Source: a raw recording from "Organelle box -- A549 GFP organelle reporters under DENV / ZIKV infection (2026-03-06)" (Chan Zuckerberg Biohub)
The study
Live A549 human lung adenocarcinoma cells, each well carrying one GFP-tagged organelle marker, were imaged in 3D on a spinning-disk confocal under four conditions: two uninfected replicate wells, Dengue virus and Zika virus. The collection allows organelles and cell shape to be compared across conditions.

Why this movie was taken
It is one of 16 uninfected control fields with this marker (wells A2 and B2); this one is from well B2. No virus was added here. Two grey panels show the same field. Left: GFP-tagged TOMM70, marking the mitochondrial outer membrane, as a maximum projection that may not span the cells' whole depth, shown with gamma 0.7 and fixed contrast; the brightest parts can saturate. Right: label-free phase reconstructed from brightfield, one plane. There is no nuclear, membrane or infection channel. Scale 0.353 µm per pixel at the file's full size. Only 4 frames, at 0, 6, 12 and 18 h after the first; cells can move, divide or detach unseen between them. Bleaching, drift and focus are uncorrected. Fields of one well may overlap and are not independent replicates. The field was not chosen for any event.

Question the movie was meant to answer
Without virus, what do the mitochondrial marker's distribution and the cells' number, shape and arrangement look like over 18 h, and does anything change?

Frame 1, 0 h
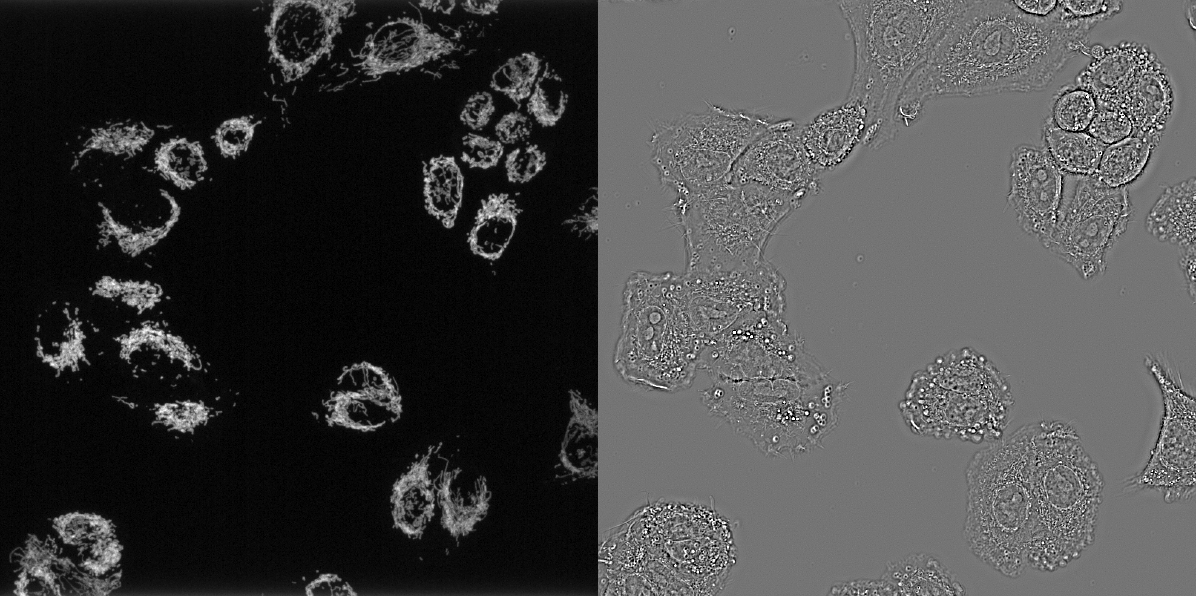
These A549 cells, a lung adenocarcinoma line, are growing without virus as a sparse epithelial culture, and their mitochondria form the tubular network expected of healthy adherent cells. TOMM70 sits in the outer mitochondrial membrane, where it receives precursor proteins from cytosolic chaperones for import, so the GFP tag outlines the organelle but does not report membrane potential or respiration. In other work, mitochondria move on microtubules and balance fusion against fission, and flaviviruses can alter that balance; this well supplies the uninfected baseline over 18 h.

At 0 h the cells sit in small contacting islands separated by bare substrate, leaving room to spread, migrate and divide. Most hold short-to-long, tangled tubules around a dark nuclear region, either as a full ring or as a crescent on one side, probably where the microtubule-organising centre lies. The thin cell margins contain few mitochondria, apart from scattered tubules that extend farther in the large, flat cells of the upper island. One tight cluster includes small, rounded, sharply bordered cells with compact networks, perhaps recently divided or weakly spread. Several cells carry refractile granules, possibly lipid droplets or vesicles, so cells differ even without infection. Widespread fragmentation is not evident.

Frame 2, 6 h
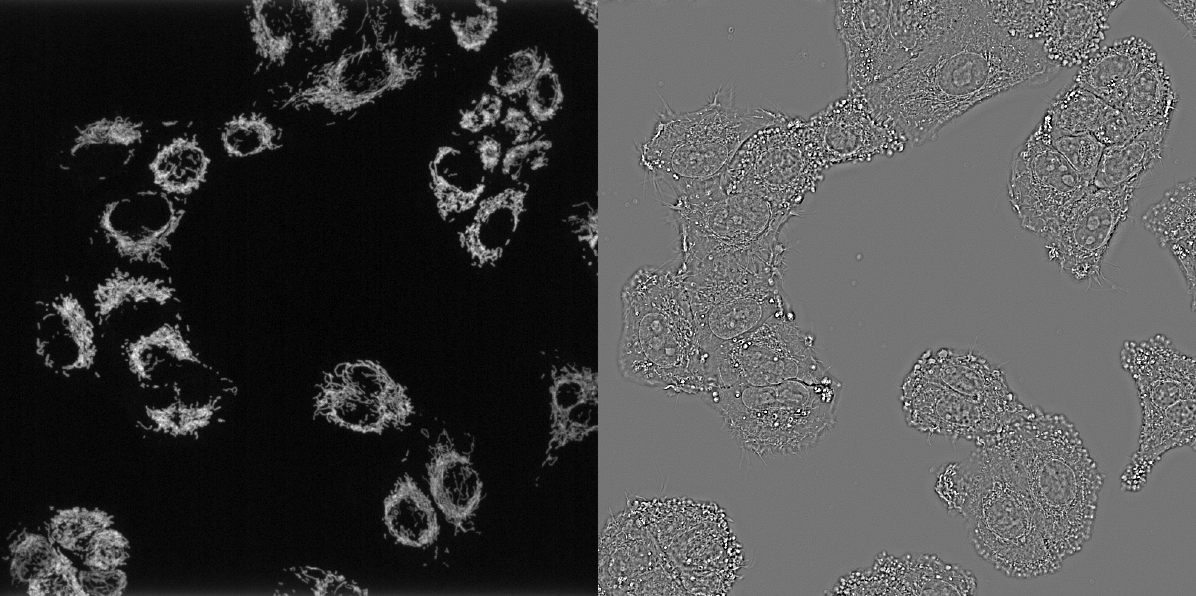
The islands stay cohesive while individual cells spread and shift, and their mitochondria reposition without losing their tubular form. The clearest change is in the tight cluster: its small, sharply outlined cells now lie flatter and join their neighbours in a continuous sheet with visible nuclei. This fits cells spreading by adhesion and actin-driven protrusion, though a different focal plane may soften some borders. Their mitochondria remain compact and irregular, so the organelles have not spread out to match. In the upper island, one large cell that held a single ring around one nucleus has probably divided: two nuclei now lie side by side there, with a mitochondrial mass on the outer side of each. Mitosis itself fell between frames.

In the long left-hand island, one cell's crescent of mitochondria has extended into a nearly closed ring around its nucleus, while neighbours keep a one-sided mass. Probably microtubule transport, together with nuclear and cell movement, redistributes the tubules. Lower down, a previously separate pair of cells now touches the two-nucleus cell, or closely joined pair, above it, enlarging that island. Extra mitochondrial masses in the lower corner could reflect division or arrival from outside the field.

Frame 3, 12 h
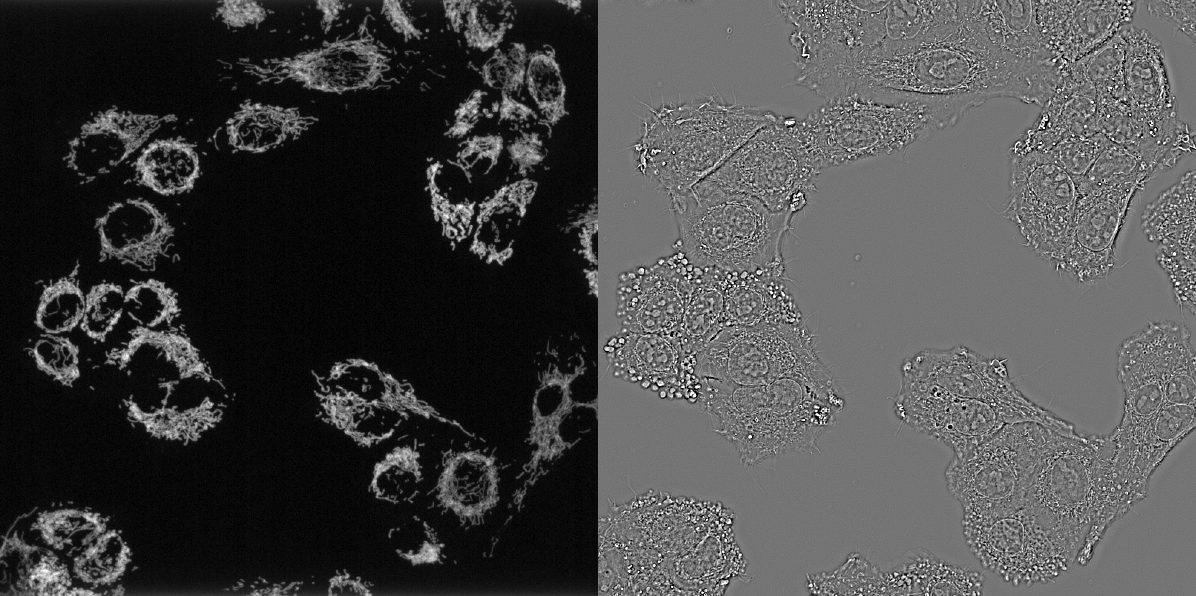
Cell number rises within the long left-hand island: where two large cells with one-sided mitochondrial masses lay, four smaller cells now sit together, each with its own compact ring or crescent around a nucleus. The simplest reading is that both divided, although rounding and cytokinesis fell between frames. Crowded, bead-like vesicles or blebs along their outer edges suggest they are still respreading, although cells with no sign of recent division also carry such beads. In other cells, Drp1-driven fission fragments mitochondria for partitioning at mitosis and fusion rebuilds them afterwards (PMC8595210); these networks are already tubular, so any such fragmentation has largely reversed.

In the lower island, one of the paired cells has probably divided too: two nuclei face each other with a smaller mitochondrial mass on the far side of each, beside the unchanged neighbour. The two-nucleus cell or pair above now extends a long tail of tubules. A spreading cell from the right edge has met this island; three nuclei lie close together in it, sharing one tubule network with no clear border between them, so it is probably multinucleate. In the upper island, a large cell has stretched along its free edge, with tubules reaching along that axis as expected for microtubule-guided organelles, and its thin margin now meets the tight cluster. The small cell linking it to the left-hand island has also flattened and lengthened. Uninfected cells therefore remodel their mitochondria considerably as they divide, spread and change shape.

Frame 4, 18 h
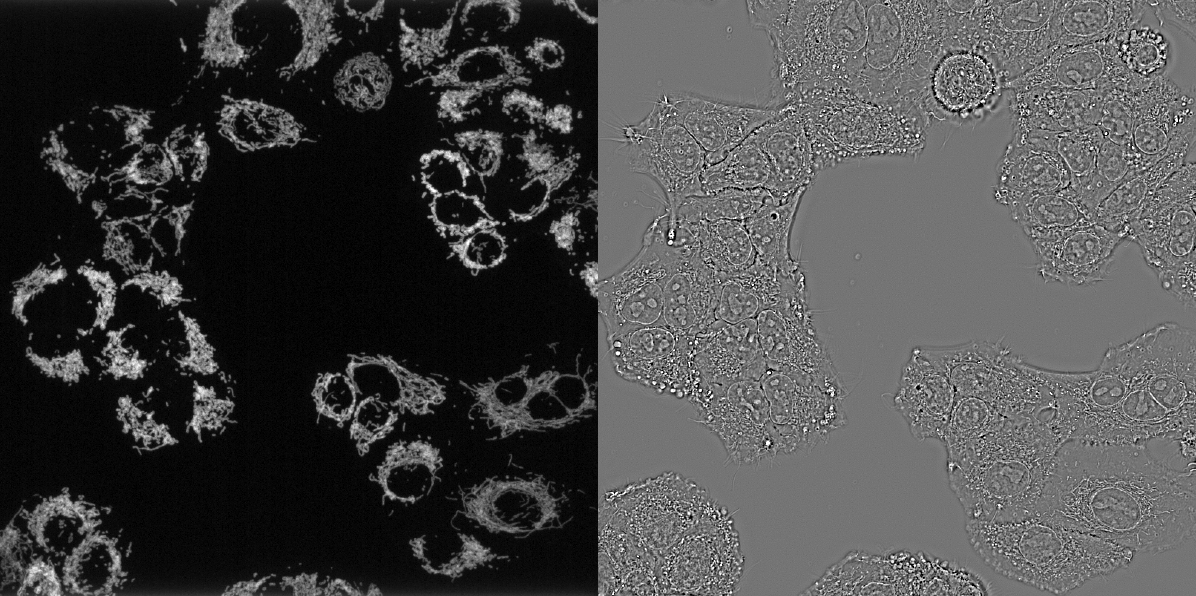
Proliferation and respreading are turning these uninfected islands into fuller epithelial sheets, and cells now cover about 65% of the field, up from 58% at 12 h. In the long left-hand island, the three upper cells and the lower pair have each given way to two or more smaller mitochondrial masses, most simply explained by further unseen divisions; at least fourteen cells now stand where there were nine. In the tight cluster, the two large outer cells have likewise been replaced by four smaller ones, most with nearly closed rings. The four small cells of the left-hand island have flattened and largely lost their edge beads, as expected if they were respreading at 12 h. Their rings have opened into outward-facing masses, leaving nuclei clustered toward the shared centre; microtubule reorganisation during spreading probably contributes.

The large, stretched cell of the upper island has probably rounded up: a sharply bordered, refractile cell about 22 µm across now occupies its place, with threadlike mitochondria filling the body and no clear nuclear outline. This suggests mitosis, but without a chromatin marker, detachment remains possible. The small linking cell beside it stays spread. A smaller, beaded round cell near the tight cluster keeps a mitochondrial ring around a clear nucleus, so it is not in mid-mitosis; it may be newly divided or poorly attached. In the lower-right island, three mitochondrial rings or crescents replace two in the two-nucleus cell or pair, probably another division. Even without virus, mitochondrial position therefore changes markedly, while most networks stay tubular.

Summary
Uninfected A549 cells adhere, spread and divide, and their mitochondria are repositioned as each cell changes shape. TOMM70 outlines the mitochondrial outer membrane; it does not report respiration. At 0 h, small islands hold cells with tubules in perinuclear rings or crescents. By 6 h, the tight cluster of rounded cells has flattened into a sheet, one crescent has become a nearly closed ring, and a large cell of the upper island has probably divided. By 12 h, two cells of the left-hand island have become four smaller, bead-edged cells, most simply by unseen divisions; one cell of the lower-right island has probably divided, and that island has met a spreading, probably multinucleate cell from the edge. By 18 h, those four cells have flattened, the other five cells of the left-hand island and two of the tight cluster have probably divided, and the large, stretched cell of the upper island has rounded up, probably for mitosis. Probably microtubule transport and cell spreading move the tubules, while fission and fusion, not resolved here, maintain them.

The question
This movie answers it largely for this field. Without virus, mitochondria remain mostly tubular and perinuclear in all four frames, with no field-wide collapse or fragmentation, but their arrangement changes within cells between ring, crescent, elongated and outward-facing forms. Cell-covered area rises steadily, from about 45% of the field to 51, 58 and 65%. Mitochondrial area grows with it, staying at 28–30% of cell area, and marker brightness within mitochondria hardly changes, so bleaching does not shape this reading. Separate short mitochondrial pieces make up about 5% of the traced network throughout, as in two other control fields, although this coarse measure cannot see breaks inside dense masses. Cell number rises in every interval, most clearly in the left-hand island, from seven cells (leaving out the small linking cell) at 0 and 6 h to nine at 12 h and at least fourteen at 18 h; movement into the field also contributes. Cells flatten, and islands extend and join. Without nuclear or membrane markers and with 6 h gaps, exact counts, lineages and deaths are uncertain. One control field also cannot establish how infection differs; the other fields and virus wells are needed.

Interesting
1. Neighbouring, likely sister cells often place their mitochondria away from each other with nuclei side by side: in the upper island from 6 h, in the lower-right island at 12 h and in several left-hand pairs at 18 h. The new cells of the tight cluster mostly have rings instead, so the pattern is common but not universal. It could reflect centrosome position or polarity set after division. I am confident of the arrangement, but not of kinship, especially within the group of four. Test with centrosome and microtubule markers plus lineage tracking.

2. The rounded cell at 18 h keeps threadlike mitochondria throughout its body. If mitotic, its network is not fully fragmented, although Drp1-driven fission is typical of mitotic mammalian cells (PMC8595210), and a rounded cell in another control field of this well holds visibly shorter pieces. The two may be at different mitotic stages. Mitosis is likely but unproven, and projection can merge short pieces. Test with H2B imaging every few minutes and Drp1 phospho-S616 staining.

3. Neighbours seem to divide close together in time: all seven cells of the left-hand island gave rise to more cells between 6 and 18 h, two by 12 h and the rest by 18 h, while only two of the eight in the tight cluster clearly did. They may be clonal relatives with aligned cell cycles. Confidence is low to moderate, since this is one island and the divisions themselves were not seen. Test with FUCCI and lineage tracking across many fields.

